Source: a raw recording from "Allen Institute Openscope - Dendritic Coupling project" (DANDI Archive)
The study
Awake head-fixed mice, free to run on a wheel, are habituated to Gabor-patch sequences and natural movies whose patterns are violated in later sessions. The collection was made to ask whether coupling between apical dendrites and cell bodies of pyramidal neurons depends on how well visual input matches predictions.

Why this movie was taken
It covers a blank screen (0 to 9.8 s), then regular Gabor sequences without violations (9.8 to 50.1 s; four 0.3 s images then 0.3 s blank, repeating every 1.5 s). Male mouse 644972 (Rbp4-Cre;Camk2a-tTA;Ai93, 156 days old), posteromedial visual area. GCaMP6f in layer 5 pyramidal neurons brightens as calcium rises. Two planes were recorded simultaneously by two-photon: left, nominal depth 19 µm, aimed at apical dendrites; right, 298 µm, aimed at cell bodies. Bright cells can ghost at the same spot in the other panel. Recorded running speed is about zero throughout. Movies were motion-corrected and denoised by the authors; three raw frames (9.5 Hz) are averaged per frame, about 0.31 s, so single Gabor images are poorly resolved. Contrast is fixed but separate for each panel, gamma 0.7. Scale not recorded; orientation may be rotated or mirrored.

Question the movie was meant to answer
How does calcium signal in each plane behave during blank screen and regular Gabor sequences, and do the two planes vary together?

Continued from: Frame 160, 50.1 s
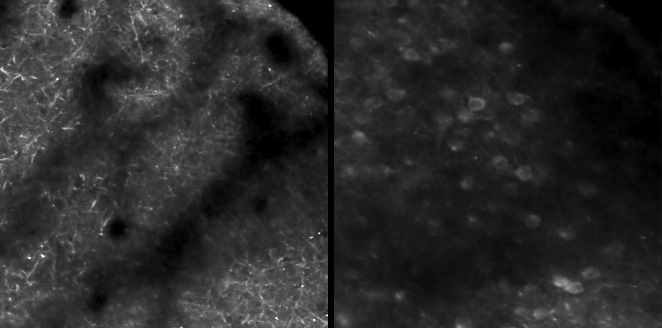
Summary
Layer 5 pyramidal neurons fire mainly in brief, individual episodes, set on a diffuse calcium signal that rises and falls in both planes together. GCaMP6f reports both. During the blank screen (0 to 9.8 s), single somata flash, and at 2.8 and 6.0 s several tuft branches flare as the diffuse glow rises by about 10 to 13%. At Gabor onset the glow climbs by roughly 8 to 10% in both planes and stays raised, with fluctuations, until about 22 s, then settles lower. Somata keep taking turns throughout.

The strongest activity comes from one cell in the bright cluster. From 25.8 s it saturates, probably through repeated bursts, and basal dendrites emerge. A forked tuft branch peaks with it at about 26.2, 27.3, 30.3 and 32.5 s, and again at 41.3 to 41.6 s; the branch always fades first. A broad event at 32.5 to 33.1 s also includes other tuft segments and three somata. Other cells then take turns, including an edge cell at 40.7 s and a neuron beside the large ring-shaped soma at 46.3 s. By 50.1 s nearly all are close to baseline.

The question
The movie answers this partly. The field-wide signals of the two planes vary together closely (correlation about 0.86), during blank and Gabors alike, in irregular upswings a few seconds apart. Shared population activity is the likely main cause, as neuropil is broadly coherent in V1 [PMC5519560], but leakage between planes, out-of-focus light and slight brain movement could add to it. Flaring structures also covary, more weakly (about 0.37 after removing ghosts and the cluster cell, against at most 0.23 when the planes are shifted in time).

Neither plane's field-wide signal shows a 1.5 s rhythm; one of about 2% or more would have stood out. The onset rise may be visual, but blank-screen rises matched it and there is only one onset. Weaker or single-cell responses could be missed, and responses to single images are poorly resolved.

Pairing of single structures is occasional. The best case is the cluster cell and forked branch, whose faint deep trace is too weak to be its source. The edge cell and one tuft segment pair twice (38.1 and 40.7 s). Counterexamples are the cluster cell's 17.0 s flare without the fork, and tuft segments without a clear soma at 49.5 s. In V1, almost all tuft events were also seen in the soma, while about 40% of somatic events faded before the tuft [PMC6974354], so unpaired segments probably have somata outside this plane. Continuity is unproven, and without violations the movie cannot test dependence on prediction.

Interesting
1. The forked branch follows the cluster cell's strongest bursts but not its smaller rises at 17.0 and 46.6 s, and it recovers within about a second while the soma stays bright for several. Tuft invasion may need intense bursting, and thin dendrites may clear calcium faster. I am confident of the timing, less so that they are one neuron. A z-stack tracing the trunk and fast recording with somatic electrophysiology would test this.

2. A soma in the upper corner is silent during the blank, then bursts at least eleven times during the Gabors, at varied phases of the cycle. Visual drive or a change of internal state could explain it; with one short blank, chance is possible. Repeated blank and Gabor blocks with pupil and face tracking would help.

3. One pair of outer-edge tuft segments flares together at 7.9, 25.5 and 43.8 s, without any one soma active each time; at 43.8 s it strengthens while the corner soma is already dimming. It is probably one neuron's tuft with its soma out of plane, or a local dendritic event. I am moderately sure that it is not driven by that corner soma. Sparse labelling, ghost-corrected traces and blocking tuft NMDA receptors would separate these.

